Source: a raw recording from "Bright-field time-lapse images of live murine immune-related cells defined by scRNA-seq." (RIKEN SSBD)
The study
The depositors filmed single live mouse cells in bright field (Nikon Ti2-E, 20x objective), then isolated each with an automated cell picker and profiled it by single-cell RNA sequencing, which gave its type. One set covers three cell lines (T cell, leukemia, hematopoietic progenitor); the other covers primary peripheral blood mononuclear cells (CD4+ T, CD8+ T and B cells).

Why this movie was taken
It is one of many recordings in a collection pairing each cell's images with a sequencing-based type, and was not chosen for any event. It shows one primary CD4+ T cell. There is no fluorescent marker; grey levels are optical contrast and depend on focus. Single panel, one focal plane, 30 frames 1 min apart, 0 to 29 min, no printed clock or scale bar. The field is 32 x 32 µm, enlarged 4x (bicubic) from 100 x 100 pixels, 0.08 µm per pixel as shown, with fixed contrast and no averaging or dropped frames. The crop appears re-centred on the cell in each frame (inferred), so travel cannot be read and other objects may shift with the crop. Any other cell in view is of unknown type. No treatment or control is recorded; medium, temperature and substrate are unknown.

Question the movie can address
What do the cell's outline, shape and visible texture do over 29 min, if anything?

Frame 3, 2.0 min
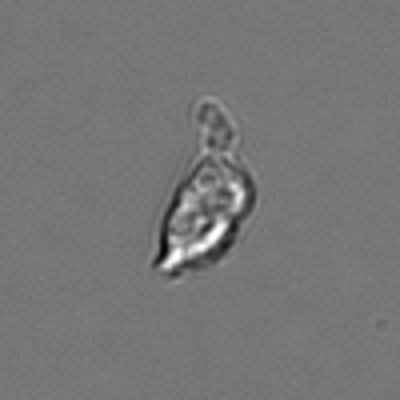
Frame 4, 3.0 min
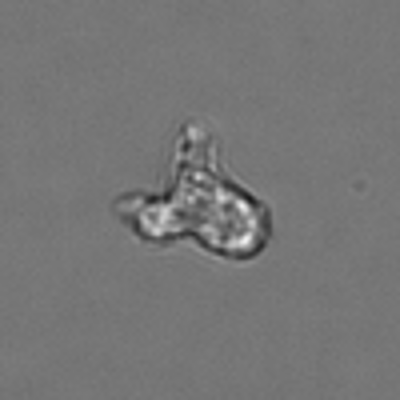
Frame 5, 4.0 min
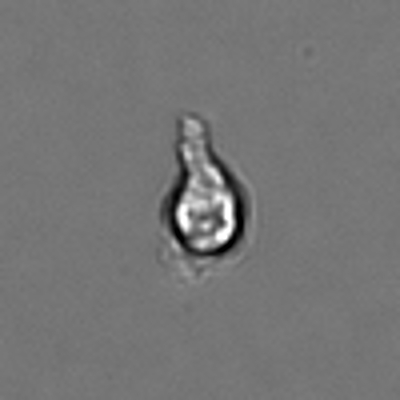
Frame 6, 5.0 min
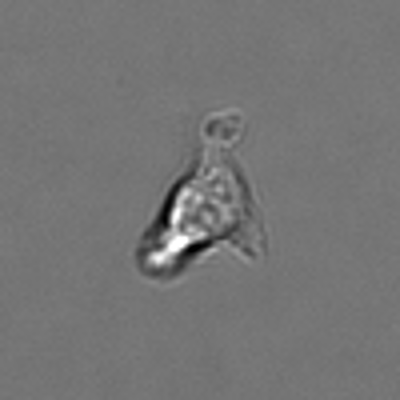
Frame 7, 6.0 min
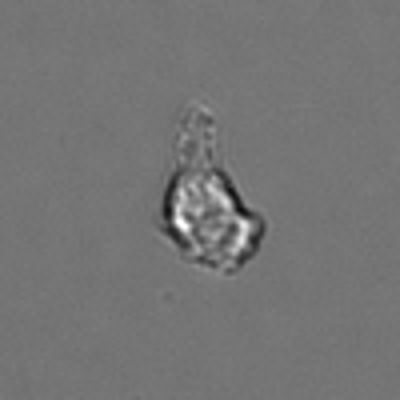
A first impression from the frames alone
Several particles stay fixed relative to one another while the T cell passes them, so active crawling can be tested. The notes use one particle at 27-29 min. Similar spots appear to cross the re-centred crop at 2-4, 6-8 and 10-11 min. By eye, each moves about 10-13 µm per minute opposite to the cell's course, and two spots at 7-8 min shift together by about the same vector. This matches the cell displacements already recovered from the background pattern, so the spots seem stationary in that pattern. If they lie on the dish, stage drift is excluded and the cell moves over the substrate. If they float, bulk flow is also unlikely. If they are dust in the optics, they say nothing about drift. Matching spots across minute gaps is inference.

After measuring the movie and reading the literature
Fixed specks cannot prove T cell crawls
Five small specks stay still while this mouse T cell moves about 350 micrometres in 29 minutes, but three smooth round T cells from one other plate travel in nearly the same direction, so the specks alone do not show whether the cell crawls or is carried along.

The decisive tests could not be run: there is no uncropped field, no neighbour beside this cell and no second plate-6 recording, and flow and adhesion were not measured. What can be said is narrower than the first reader hoped. The specks are real and fixed, but they do not show that the cell crawls.

Background registration works in 29 of 29 steps. Relative to it this one cell covers 366 um, almost straight, at 12.6 um/min. Five of five specks that could be followed keep their places to about 0.12 um rms per axis, and C and D shift together at 7-8 min. Their apparent movement is made by the cell-centred crop.

The background itself is no dish reference. In the only overlapping pair of movies, a plate-8 and a plate-7 recording share it with r 0.83, so there it belongs to the camera or optics; for this movie that is inferred. The large speck at 27-29 min shifts against it by 0.7-0.9 px, which 0 of 228 artificial camera-fixed spots did. It is therefore a sample object, and excludes stage drift for those two steps. The small specks are undecided: most lie within the artificial-spot error.

Nor do specks test flow. Free particles would diffuse several micrometres a minute (calculated). These do not, so they are stuck or optical, and stuck debris stays put while liquid moves past.

The comparison that matters is with other cells. Three of three plate-8 T cells stay round yet travel on headings of 74-81 deg, against 73 deg here; plate8_81 goes 310 um at 10.8 um/min with straightness 0.99. Two of two B cells show no net travel. A shared bias, such as flow or tilt on loosely attached cells, is the best explanation at about 60%. The evidence is modest: three cells share a plate, so the match between plates is two recordings differing by 4 deg, p about 0.02, noticed after the fact.

Several results go against it. Steps are not synchronous between movies, plate8_80 falls from 12 to 2 um/min and plate8_9 pauses. The main cell deforms continually; its axis lies a median 9 deg from its course, its bulky end leads in 88% of 25 elongated steps, and it steps back once. Crawling may well contribute, although a dragged tail would look alike.

The record has no paper and searches found none. PMC10562802 already names uncontrolled drift of weakly adhesive T cells as a problem and gives 14.2 um/min for crawling. Nothing biological is left as new. For this movie, travel should not be called migration until a shared drift has been tested in the uncropped field.

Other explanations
Active crawling or swimming provides most of the travel (about 30%): for, the polarised shape, axis alignment, leading bulky end, the back step, no step synchrony with other cells, and the published 14.2 um/min for crawling human naive T cells (PMC10562802). Against, 3 of 3 round cells in another plate share the heading. A dragged tail would give the same alignment. A mixture is likely.

Stage or dish drift relative to the camera (about 5%): for, shared heading, and a camera-fixed background cannot see it. Against, spot F is not camera-fixed yet does not move with the cell, which excludes it for 27-29 min (1 spot, 2 steps); B cells show no net travel; plate8_80 stops mid-movie. For earlier minutes it survives only if A-E are optical dust. No cell-co-moving background component was found in main (residual r 0.006 +- 0.007), but weak dish texture may be undetectable.

Common chemical cue (about 5%): would need the same image direction in two plates and travel of round cells without visible polarity; no cue is recorded.

Separate question, are A-E optical dust? Undecided (about 30% dust): they look alike and mostly stay within the artificial camera-fixed null; A exceeds it.

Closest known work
Nearest, opened (passages): PMC10562802, human naive CD4+ T cells. It says gradient devices are generally flow-based or do not control residual drifts, washing away weakly or non-adhesive cells; polarised adherent cells crawl at 14.2 um/min, non-adherent ones move at 6.2 um/min (swimming); non-adherent cells are washed away when flow starts. Same: weakly attached T cells, similar speed, the same confound. Differs: human cells, coated channels, adhesion imaged; here mouse blood cells on an unknown surface. Left as new: nothing biological, only a technical caution about this dataset.
Opened (passages): PMC11355451, stage drift and jitter in multi-sample time-lapse. Same: the stage-drift rival. Differs: no lymphocytes, an alignment method.
Not opened, abstract only: PMC2845813 (about 13 um/min, primary T cells with SDF-1); PMC3212573 (amoeboid walking, gliding, swimming). Leads only.

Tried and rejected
Background as a dish reference: rejected, since it is shared across plates 7 and 8 in the one pair that overlaps. Placing main in the other movies' camera coordinates to test for dust: no significant match (z 19-22 against second best 18-21). Shared instantaneous drift: step vectors not synchronous. Second, dish-fixed background component: none in main, but subtraction left camera-fixed signal (r 0.2-0.36) and values of 0.04-0.09 in slow cells are not interpretable. Weak candidates H, I, K not used. Gain-boosted sheets saturated and were not used.
Registration limits: integer shifts closed in all 28 triples in three movies but failed in 8 of 24 in main, about half-pixel uncertainty; artificial spots in a check include that error.
Could processing have made it? Cell-centred cropping makes fixed objects appear to move and hides travel; that is what creates the apparent spot motion, and is undone by registration. Bicubic enlargement was reversed by binning to native pixels. There is no projection, averaging or dropped frame. Cropping also removes the neighbours that would decide the cause.

